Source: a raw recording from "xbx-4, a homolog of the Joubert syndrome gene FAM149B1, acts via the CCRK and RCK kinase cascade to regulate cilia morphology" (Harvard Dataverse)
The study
The authors filmed GFP-tagged XBX-4 in sensory cilia of live C. elegans, in wild type and in mutants of dyf-18 (the worm CCRK kinase), to make kymographs and measure particle velocities. Recordings cover AWA, amphid and phasmid cilia; the deposit includes those used for kymographs and those filed as not moving or discarded.

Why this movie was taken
It is one of the wild-type AWA recordings. It shows a live worm's head, imaged at the cilia of the AWA olfactory neuron. Grey is XBX-4::GFP, from a gpa-4-derived AWA promoter (promoter and tag order inferred from the file name); dendrites and tissue autofluorescence may also appear. Single plane, one channel (488 nm), 0.133 µm per pixel, field about 68 µm wide. There are 160 frames, 0.302 s apart (0 to 48.0 s), each the mean of 3 raw frames, so very fast movement may blur. Contrast is fixed (gamma 0.7), bright spots may clip, and there is no bleach correction. The stack was probably motion-aligned: shifting black borders and whole-image jumps or rotations can be artefacts. No stimulus is recorded; age, immobilisation and orientation are unknown.

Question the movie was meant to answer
Where is XBX-4::GFP in wild-type AWA cilia, and does any of it move along them; if so, in which direction and how fast?

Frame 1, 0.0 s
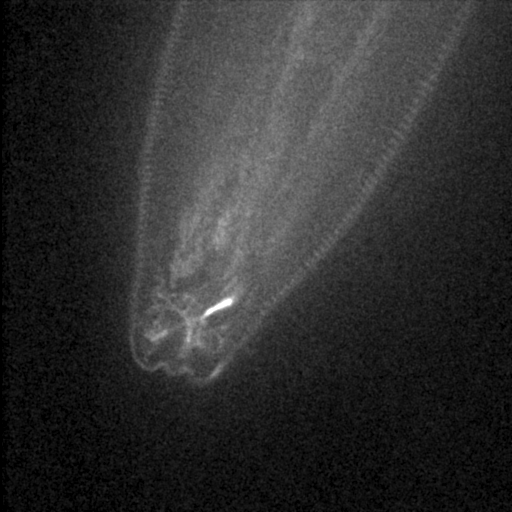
AWA is a paired olfactory neuron. Each cell sends a dendrite to the nose, where it ends in a sensory cilium embedded in the amphid sheath glia, and odorant receptors such as ODR-10 act there. Cilia make no protein of their own. In C. elegans generally, kinesin-2 motors carry cargo trains from the ciliary base toward the tip and dynein-2 returns them, often at about a micrometre per second (in amphid cilia roughly 0.75-1.25 µm/s outward and 1.1-1.35 µm/s back [PMC3112216]). The kinases DYF-5 and DYF-18 help control that transport and cilium length, so the recording asks whether XBX-4 rides along the axoneme in either direction or simply resides there.

At the start, XBX-4::GFP is already strongly concentrated in one rod about 5 µm long just behind the nose tip, probably the main shaft of an AWA cilium. Its wider end adjoins a faint streak running back into the head, probably the distal dendrite, so I take that end as the base and the narrowing end as distal. AWA's fine branches are not resolved. A dimmer short streak across the mouth could be the partner cilium out of focus, but this is uncertain. The buccal lining, pharyngeal region and ridged cuticle probably show mostly autofluorescence. One frame cannot show transport, and clipping may hide particles inside the rod.

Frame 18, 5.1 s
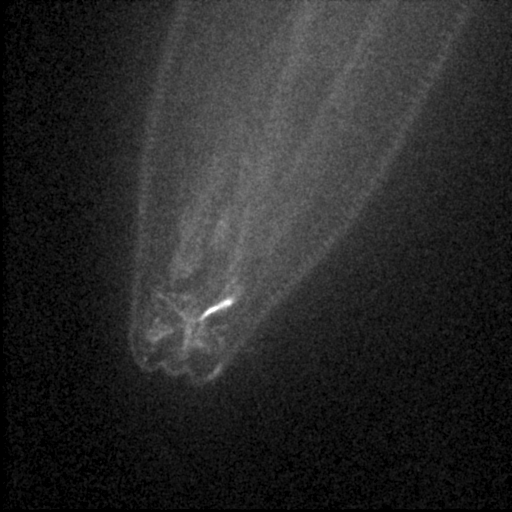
XBX-4::GFP stays concentrated in the same AWA cilium for these 5 s, with no visible loss into the dendrite, so most of it probably resides there or exchanges without changing the overall distribution. The rod keeps its length and place but dims by about a tenth, while the head tissue fades by about a fifth. Photobleaching plus a slight focal shift, which also softens the cuticle ridges, explains this better than export of XBX-4; clipping makes the shaft's own loss look smaller than it is.

With less clipping, the shaft appears gently curved, with its strongest signal near the presumed base and a thinner distal part. That could reflect more XBX-4 proximally, or a distal shaft tilting out of focus. A thin process runs from the wide end back into the head, supporting its identification as the dendrite. The streak across the mouth has become more diffuse, so the partner cilium remains uncertain.

A small part of the pool probably moves. Faint brightness fluctuations shift along the shaft toward the tip from frame to frame, at about 0.8 µm/s, with no matching shift toward the base. That pace fits kinesin-2 carrying XBX-4 outward, although no single particle is clear enough to trace yet and the clipped proximal part cannot be read.

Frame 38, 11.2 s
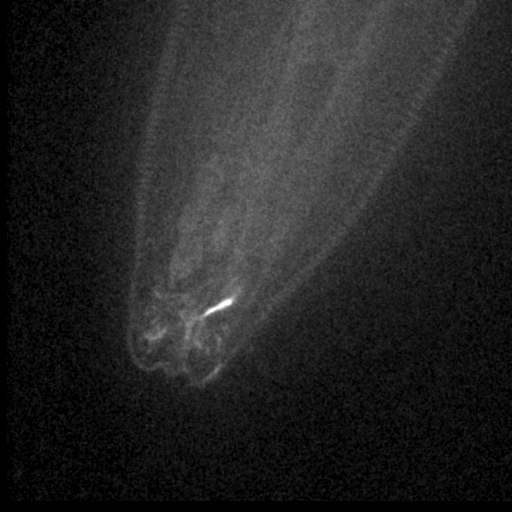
AWA keeps XBX-4::GFP in the same part of the cell: the shaft holds its place, remains strongest toward the presumed base, and is nearly as bright as it was 6 s ago. With so little net loss, the pool there is either largely retained or balanced by exchange. The proximal bias grows, from roughly even to about 1.5 times the distal shaft, which suggests more XBX-4 in that half, although a greater shaft diameter or tilt could give the same pattern.

Against this standing pool, a small amount of XBX-4 probably travels outward. A notch dims the middle of the shaft near 5.5 s, and from 7.0 to 9.4 s a faint brighter patch advances through the distal half, from about 2.6 to 4.7 µm beyond the base, at about 0.8 µm/s. The pace and tipward direction fit transport by kinesin-2. The patch is only about 5% brighter than its surroundings, so this one track is suggestive rather than secure.

The head itself probably rocks slightly in depth. The lines around the mouth soften near 7 s, sharpen again, then blur by 11.2 s, while a dark oval deeper in the head shows best at those same blurred moments. The shaft's straighter look and the fading dendrite-like process therefore probably reflect a changed view, not axoneme bending or XBX-4 leaving the dendrite.

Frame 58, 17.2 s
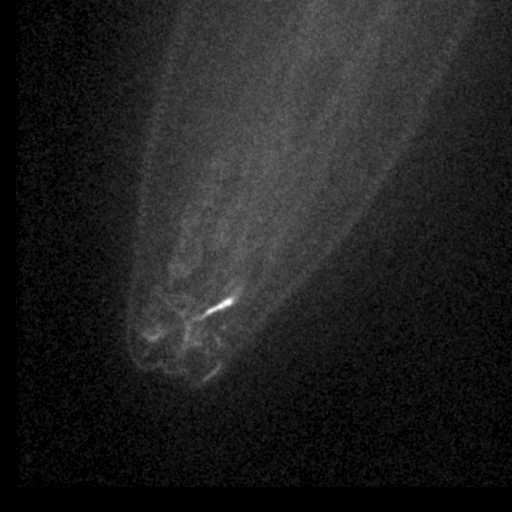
AWA still holds XBX-4::GFP in the same shaft, now with a clearer internal pattern: the signal peaks in a small swelling close to the presumed base, continues through the middle and tapers into a faint distal thread. The swelling stays there throughout, so it looks like a standing enrichment rather than a particle setting off. It could mark the proximal axoneme or the membrane compartment around the base, but without a base marker I cannot separate these. The diffuse signal just behind it, bending back into the head, still fits the end of the dendrite.

Beyond the swelling, XBX-4 does move. At 16.3 s a compact bright spot stands out in mid-shaft, about 2.8 µm beyond the base, and it reaches about 3.6 µm by 17.2 s, advancing at about 1 µm/s. A weaker patch runs ahead of it from 14.6 to 16.3 s. Such spots on the anterograde path fit XBX-4 carried by kinesin-2 trains; a passing tilt would brighten a broad stretch of shaft rather than a spot half a micrometre wide. The swelling does not move with them, so a large resident pool and a small mobile fraction appear to coexist.

The shaft dims modestly while its place holds, and the body-wall cuticle fades and softens too. Bleaching with slight defocus therefore remains likelier than export.

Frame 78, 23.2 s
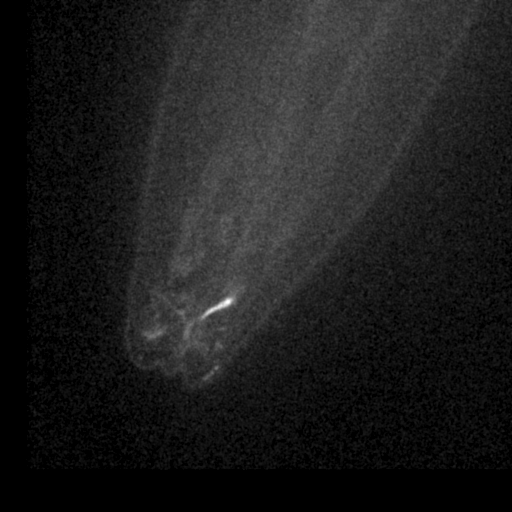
AWA keeps its large XBX-4::GFP pool in place for another 6 s while a little of it goes on moving outward. The spot seen in mid-shaft just before continues toward the tip, from about 3.6 µm beyond the base at 17.2 s to 4.5 µm at 18.2 s, still at about 1 µm/s, and fades into the thin distal thread. Fainter brightening follows through the proximal and middle shaft between 17 and 19 s at a similar pace. This fits successive trains carrying XBX-4, although the later ones are less distinct, and no return movement stands out.

The swelling near the presumed base evens out with the middle of the shaft around 18-20 s and is distinct again from about 21.5 s, while its position does not change. Some XBX-4 leaving and being replaced could do this, but so could tilt. A standing pool that is retained, or steadily replaced, still describes most of the signal. The dim signal behind the base does not brighten, so there is no sign of net export into the dendrite.

The shaft looks slightly more curved and its distal thread is weaker, but similar curvature appeared near 5 s and surrounding tissue has also faded. A small tilt or focus change plus bleaching is likelier than axoneme bending or loss of distal XBX-4.

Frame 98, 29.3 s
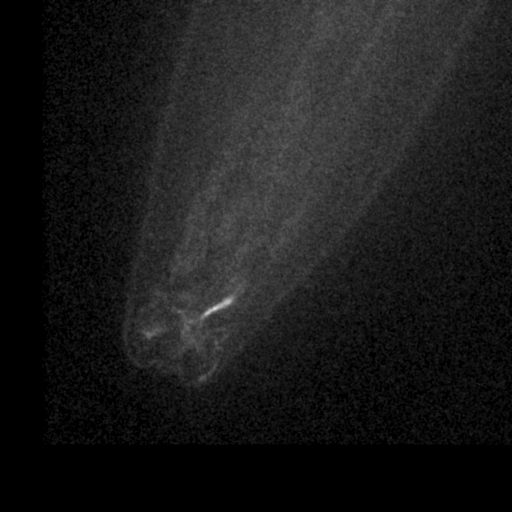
AWA still retains XBX-4::GFP along the whole shaft, but its proximal enrichment is now less pronounced. The swelling at the presumed base flattens into a more even taper from about 26 s, and the shaft looks straighter and dimmer, while its place holds. The shaft loses about a fifth of its signal over these 6 s and the head tissue only about a tenth. GFP bleaching faster than autofluorescence, or the shaft leaving focus, could explain the difference; XBX-4 leaving the cilium is possible, but the signal behind the base does not rise. The nose-tip rim and the lines around the mouth change shape over the same seconds, so head tilt or focus, plus bleaching, probably explains most of it. The proximal bias persists, but the swelling's prominence depends partly on the view.

Near 28.7 s a brighter patch appears in mid-shaft, about 2.6 µm beyond the base, and edges toward the tip by 29.3 s. It is not seen leaving the swelling, so a wholesale release of XBX-4 from the base is not supported; a single train lifting a little cargo out of the pool would look like this.

The faint process behind the base curves back into the head a little more clearly, consistent with the distal dendrite coming into view; a small amount of XBX-4 there is possible. The streak across the mouth persists without resolving into a shaft, so the partner cilium remains unconfirmed.

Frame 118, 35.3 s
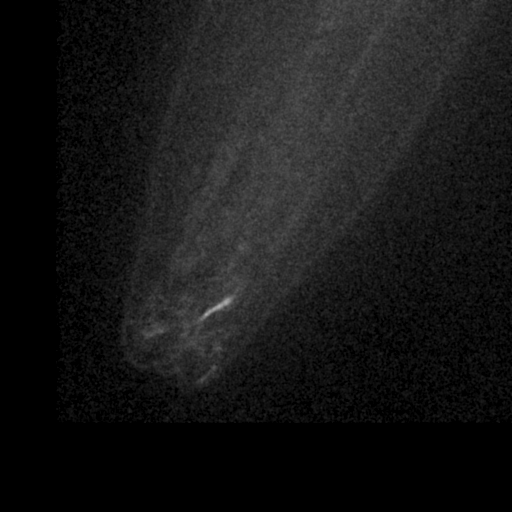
AWA keeps its XBX-4::GFP pool in the shaft, but the enrichment at the presumed base comes and goes. The swelling is distinct again at 30-31 s, merges into an even taper by about 31.5-33 s, then partly returns by 34-35 s, while the shaft keeps its place. A reversible change over 1-2 s fits small changes in tilt or focus; XBX-4 loading and leaving remains possible.

The patch that appeared in mid-shaft near 28.7 s advances to about 4.3 µm beyond the base by 30.8 s, at about 0.9 µm/s overall, though it fades and the path is uneven after 30 s. It was already beyond the swelling before the swelling brightened at 30 s, so it is not material released from that peak. Over this interval as a whole, fluctuations also hint at movement back toward the base at about 1.3 µm/s, close to known dynein-2 speeds in amphid cilia [PMC3112216]. The hint is confined to these few seconds and no return track is clean, so I do not claim retrograde transport.

By 35.3 s the shaft looks slightly sinuous and dimmer. The lining around the mouth and the nose-tip rim fade and soften too, again pointing to focus and bleaching rather than axoneme bending or XBX-4 export. A faint dot lies about 7 µm behind the base at 35.3 s; it could be dendritic material or autofluorescence, and one view cannot show movement. The streak across the mouth persists but remains unidentified.

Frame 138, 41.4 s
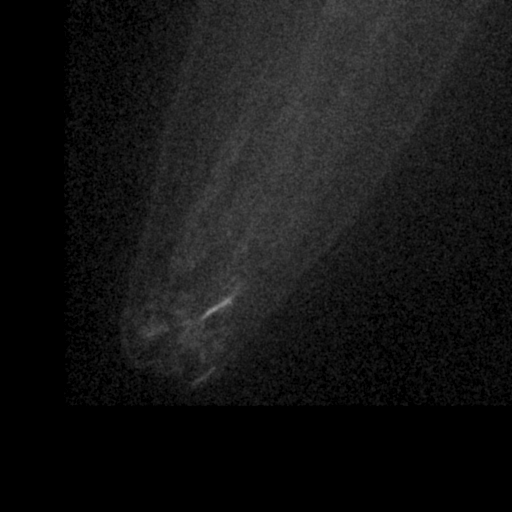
AWA holds XBX-4::GFP in the same shaft, about 5 µm long, but the brightest part is no longer near the base. From about 37 s the peak lies in the distal half, close to 3.6 µm beyond the base, and the two halves are nearly equal, after 36 s in which the base usually led. XBX-4 could have shifted outward along the shaft, or the base could have tilted out of focus or bleached faster after its long bright period; the movie does not separate these. By 41.4 s the shaft also looks thinner and dimmer. The lining around the mouth and the nose-tip rim blur at the same moment, so a focus change contributes.

Two bright patches advance toward the tip as this happens. One goes from about 2.4 to 5.0 µm beyond the base at 36.3-38.1 s, at about 1.3 µm/s; another goes from about 3.6 to 5.0 µm at 39.0-40.8 s, at about 0.9 µm/s after lingering for half a second. Both fit outward transport of XBX-4 in the distal shaft, with moderate confidence because the signal is now weak.

A faint haze beside and behind the base becomes clearer at 41.4 s, with a weak line running back into the head. This fits the distal dendrite or periciliary membrane coming into the plane and gives no evidence of XBX-4 flowing out of the cilium. The dot seen behind the base at 35.3 s cannot be followed afterwards, so it does not support dendritic transport. The streak across the mouth remains unidentified.

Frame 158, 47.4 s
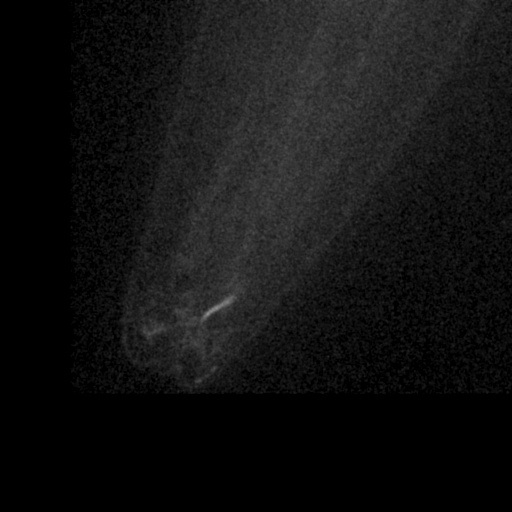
AWA ends the recording with its XBX-4::GFP pool still in the same roughly 5 µm shaft, so a retained or steadily exchanging ciliary pool remains the best reading. The pool now leans distally: the peak stays about 3.6 µm beyond the base, most strongly at 43-44 s and again near 46 s, and the base recovers only brief equality with it, near 41.7 and 47.1 s. The lean has lasted since about 37 s, so it is not a passing cluster. A real outward shift of XBX-4, a lasting tilt that favours the distal shaft, or greater bleaching at the base could each produce it. The bright distal patch at 43.5 s stays roughly in place and then weakens, and no movement in either direction is measurable in this dim interval.

The haze behind the base fades again by 47.4 s, which fits the dendrite or periciliary membrane leaving focus better than export of XBX-4. Weak, diffuse signal beyond the distal end, broadest near 44.4 s, might include AWA's fine branches, but mouth-lining autofluorescence is just as plausible. The streak across the mouth sharpens into a hook, so a partner cilium remains unproven.

The cilium therefore keeps most of its XBX-4 along the shaft, with a proximal bias that gives way to a distal one late on, while the outward movement seen earlier is no longer detectable here.

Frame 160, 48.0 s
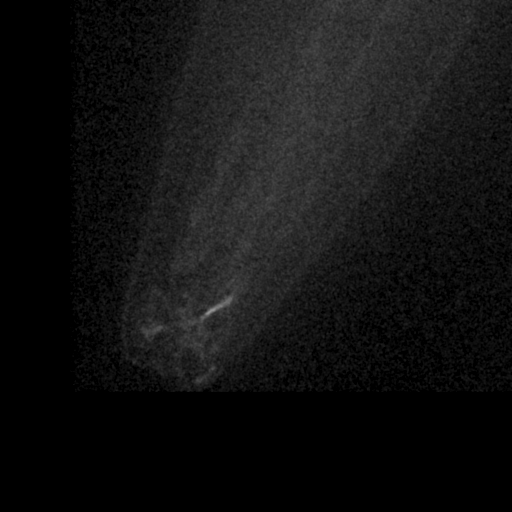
AWA keeps its XBX-4::GFP in the same shaft through the last 0.6 s, with no net change in where the pool sits; it still leans slightly toward the distal half. The shaft loses its slight bend and looks thinner and straighter, while the mouth lining and nose-tip rim also change shape. A small tilt or focus shift is therefore likelier than axoneme bending.

Cargo at 1 µm/s would advance only about 0.6 µm in this time. No discrete spot stands out from the resident signal, which is now less than a third of its starting brightness, so these last views neither add to nor weaken the case for outward transport.

A faint trace continues past the distal end toward the mouth at 47.7 and 48.0 s. It could be thin distal AWA branches or mouth-lining autofluorescence. The movie thus shows where XBX-4 is concentrated, probably the AWA ciliary shaft, with a small fraction moving tipward at about 0.9 µm/s earlier in the recording.

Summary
AWA builds its odour-sensing cilium from proteins made in the cell body, so XBX-4 must enter at the ciliary base and then be retained, carried by motors or exchanged by diffusion. From 0 to 48.0 s, XBX-4::GFP stays concentrated in one shaft about 5 µm long behind the nose, probably an AWA cilium, with only faint signal in the presumed dendrite. Against this resident pool, faint spots advance through the distal half of the shaft toward the tip at about 0.8-1.0 µm/s; the clearest runs from 16.3 to 18.2 s. The pool leans toward the presumed base until about 36 s, in a swelling that fades and returns, and from about 37 s its brightest part lies in the distal half until the end. Mouth and cuticle detail often changes at the same times, so tilt or focus probably explains much of this. The shaft and surrounding tissue both lose about 70% of their signal, which fits bleaching better than export. The shaft's fixed place partly reflects alignment: if the growing borders record that correction, the head slid about 19 µm nose-first.

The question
The movie answers location well and movement partly. XBX-4::GFP fills the same presumed AWA shaft throughout. Cell identity and polarity rest on the promoter and anatomy, without a cilium or base marker, and AWA's fine distal branches are not resolved.

Some XBX-4 moves from base toward tip. Followed in every frame, brightness fluctuations in the distal half of the shaft shift tipward at about 0.9 µm/s, clearly more than when the frames are put in random order, and strips of head tissue beside the shaft show no comparable shift over the movie. Separate tracks at 7.0-9.4, 16.3-18.2, 28.7-30.8 and 39.0-40.8 s run at 0.8-1.0 µm/s, and one at 36.3-38.1 s at about 1.3 µm/s. These speeds fall within or near the range for anterograde transport in amphid cilia, 0.75-1.25 µm/s [PMC3112216]. Most single tracks are faint, so the overall direction and speed are more secure than any one of them. Movement back toward the base is only hinted at, at 1.2-1.3 µm/s, mainly between 30 and 36 s, and is not established. In the proximal half no movement is detectable, but clipping and the dense pool could hide it.

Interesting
1. A large resident XBX-4::GFP pool coexists with a small tipward-moving fraction (16.3-18.2 s is the best case). XBX-4 may ride kinesin-2 trains while most of it is bound or diffusing. Confidence is moderate to high for tipward movement, low for the motor. Test with two-colour imaging of an IFT protein, kinesin mutants, and FRAP of each half.

2. XBX-4::GFP favours the proximal shaft early (11.2 and 17 s) and the distal shaft after 37 s. This could be a real outward shift, or tilt and uneven bleaching. Confidence is moderate for the change in signal, low for its cause. Test with a membrane or axoneme reference for ratio imaging, and z-stacks.

3. A dimmer streak across the mouth persists from 0.0 to 48.0 s, and a short, straight streak at the nose-tip rim, roughly parallel to the shaft, is also present from the start. The first could be the partner AWA cilium out of plane; the second is probably lip cuticle seen edge-on. Both fade with the surrounding tissue, so autofluorescence is possible for each. Confidence is low. Test with z-stacks, an AWA membrane marker and untagged worms.

